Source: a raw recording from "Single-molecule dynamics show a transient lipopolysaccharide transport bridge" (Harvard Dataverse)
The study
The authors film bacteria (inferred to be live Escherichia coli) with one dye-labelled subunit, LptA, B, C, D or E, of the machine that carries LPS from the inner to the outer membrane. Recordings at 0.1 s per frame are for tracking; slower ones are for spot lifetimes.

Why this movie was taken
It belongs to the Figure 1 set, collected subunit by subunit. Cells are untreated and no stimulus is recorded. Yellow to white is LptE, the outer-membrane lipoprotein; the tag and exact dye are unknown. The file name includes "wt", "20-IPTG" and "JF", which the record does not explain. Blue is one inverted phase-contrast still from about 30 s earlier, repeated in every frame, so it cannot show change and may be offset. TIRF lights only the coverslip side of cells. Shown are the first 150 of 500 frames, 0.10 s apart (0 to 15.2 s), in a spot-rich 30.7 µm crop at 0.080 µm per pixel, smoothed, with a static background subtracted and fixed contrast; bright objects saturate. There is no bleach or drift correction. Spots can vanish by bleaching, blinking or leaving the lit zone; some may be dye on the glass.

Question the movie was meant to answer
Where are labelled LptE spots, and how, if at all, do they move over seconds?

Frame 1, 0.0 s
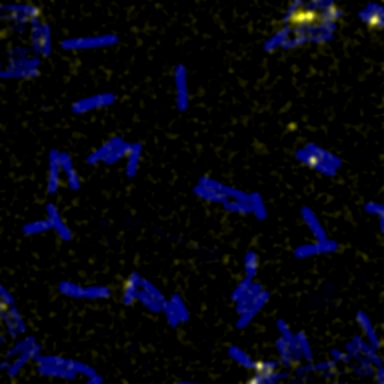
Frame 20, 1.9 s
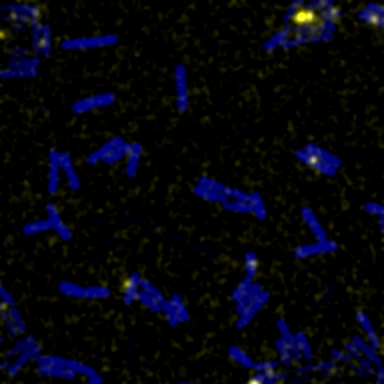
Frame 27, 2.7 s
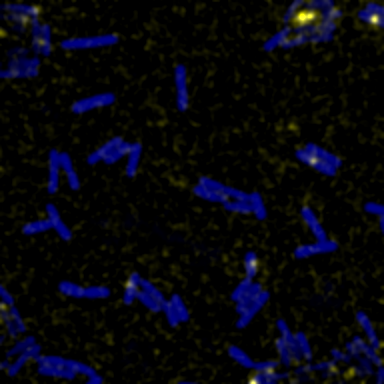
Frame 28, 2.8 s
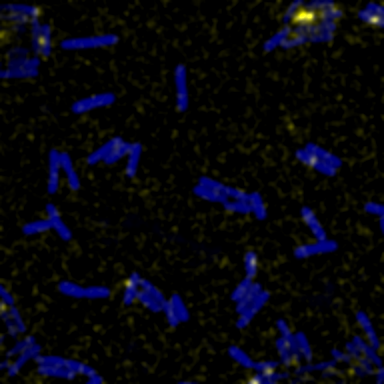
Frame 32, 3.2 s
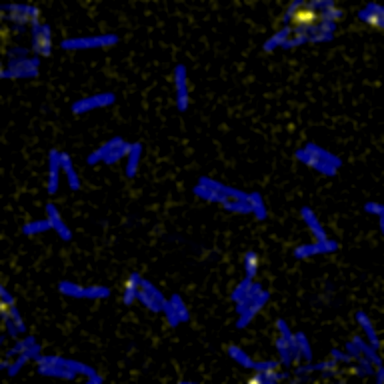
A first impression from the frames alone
One LptE spot creeps about 0.4 µm from flank to pole while other followed spots stay still. Seen: the spot shifts poleward over about 6.3 s, then parks, while the pair's spot and the chain-end spot scatter by only about 0.03-0.04 µm, so whole-field drift is unlikely. Known: LptE plugs the LptD barrel, and barrels are slow and confined. Inference: this may be a barrel-bound LptE crossing a small confinement zone, whereas the still spots have an extra anchor or are stuck dye. That would mean two LptE mobility states. Sliding or tilting of this one cell is the main rival, because the outline is a single still from about 30 s earlier.

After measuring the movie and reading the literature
One LptE spot wanders, then stops
In one bacterium a labelled LptE spot shifted about 0.4 micrometre in six seconds and then stayed almost still for about four seconds, while nearly all other tracked LptE spots stayed put; we cannot tell whether the protein or its cell moved.

The test that would decide this finding could not be run: there is no live cell outline and only one spot in the cell, so movement of LptE and movement of its cell are not separated.

LptE plugs LptD, the barrel that delivers LPS to the cell surface. In a crowded, wall-anchored outer membrane most LptE should hardly move, and that is what is seen. Across four LptE movies, 46 on-cell tracks of at least 20 frames were found, most with an extent below about 0.1 µm. Four stood out; one was a swap between two neighbours and one probably two overlapping emitters. That leaves 2 of 46: the spot flagged here, and one in wt-008 beside a still spot. In one LptB movie 7 of 16 tracks move over 0.25 µm, so the method can find motion.

The first reader's observation is right for this one spot. It shifts about 0.4 µm in six seconds while reference spots stay within tens of nanometres, then stays near SD 28 nm per axis for about four seconds. It may shift again by about 0.14 µm before vanishing in one step, but shifts that large occur in 8 of 390 windows elsewhere, so I do not rely on it.

Poleward transport is not needed: free diffusion explains the path (P = 0.15), although straightness is borderline (P = 0.03-0.05). The change in mobility is stronger. A single diffusion coefficient fits poorly, with a stop this tight expected in 0.25% of simulated tracks after scanning windows and lengths; the parked value is about nine-fold lower but not proven zero. The result weakens at 45-50 frame lengths and if D is as low as 0.001.

What moved? LptE wandering and then held (about 0.45) is only slightly ahead of the cell sliding or rolling and sticking (about 0.4). Evidence against my reading: the spot brightens toward the midline, as a settling cell could cause, and the other mover drifts steadily (P = 0.013 against free diffusion), so it does not replicate a wander-and-stop. 'Two mobility states' is partly supported: one track changes behaviour, which argues against fixed classes, and nothing identifies an anchor or LptD binding.

Smoothing, enlargement and clipping cannot produce the path; projection of a moving cell could. The source paper was not readable; the record makes an LptE mobility plot likely. The nearest paper opened, PMC13043748, reports confinement zones of about 0.54 µm for CirA and LPS, large enough to hold this path. Slow outer-membrane motion is ordinary. What would be new, arrest of one LptE within a track, rests on one track in one possibly moving cell.

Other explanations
1. This cell slid or rolled on the glass and then stuck (about 0.4). For: brightening toward the midline and a simultaneous stop suit a settling cell; the only other clear mover shows steady drift (about 0.2 µm/s; 2dLL 9.2, bootstrap P = 0.013 against free diffusion), which suits a sliding cell better than a wandering molecule. Against: pure tilt is geometrically poor (about 40 degrees needed, inference) and there is no field or whole-clump motion. Not excluded: after spot loss the cell (3.68) was no brighter than background (3.56), so no live outline. 2. LptE not bound to LptD (about 0.1): not distinguishable. 3. Dye on the glass or cell surface (about 0.05). 4. Drift, localisation noise or two blinking emitters (under 0.03): still references, continuous path, unchanged width and one-step loss speak against. A confinement-zone crossing is possible but its edge cannot be fitted from one track.

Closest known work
Nearest opened: PMC13043748 (passages read): single-molecule tracking in the E. coli outer membrane; CirA and wild-type LPS confined, D about 0.018 µm²/s, diameter about 0.54 µm; two LPS populations only in imp4213 or with chelators. Same: slow, confined motion on this scale, and mobility classes. Differs: not LptE, D several times higher, no within-track stop in the passages read. PMC5147803 (passages read): FepA confined to 0.18 µm radius; same kind of barrel confinement, other protein and time scale. PMC12498426 (passages read): NMR, cites the source on bridge lifetime, no LptE tracking. PMC10794137 (opened, no match to search words). PMC10842706: not opened. Left as possibly new: one LptE track that changes mobility, if the cell was still.

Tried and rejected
First tracking was seeded in the wrong place and followed noise; discarded. Directed transport: not needed. Apparent mover at (303,16), main: identity swapping between two bright neighbours. Apparent mover at (185,12), other4: shifts only when brightness halves, probably two overlapping emitters. First drift fit of the other4 mover gave an impossible 0.46 µm localisation error; discarded and redone with joint two-spot fits. Cell background as a live outline failed. Not run: fixed cells, second marker, full 500 frames (not available); more LptB movies, and a stop search in all tracks. Counts are of tracks, not molecules: 46 on-cell tracks correspond to 49 clustered on-cell positions by another method, and both are biased to bright, slow spots. Literature searches found no such event.

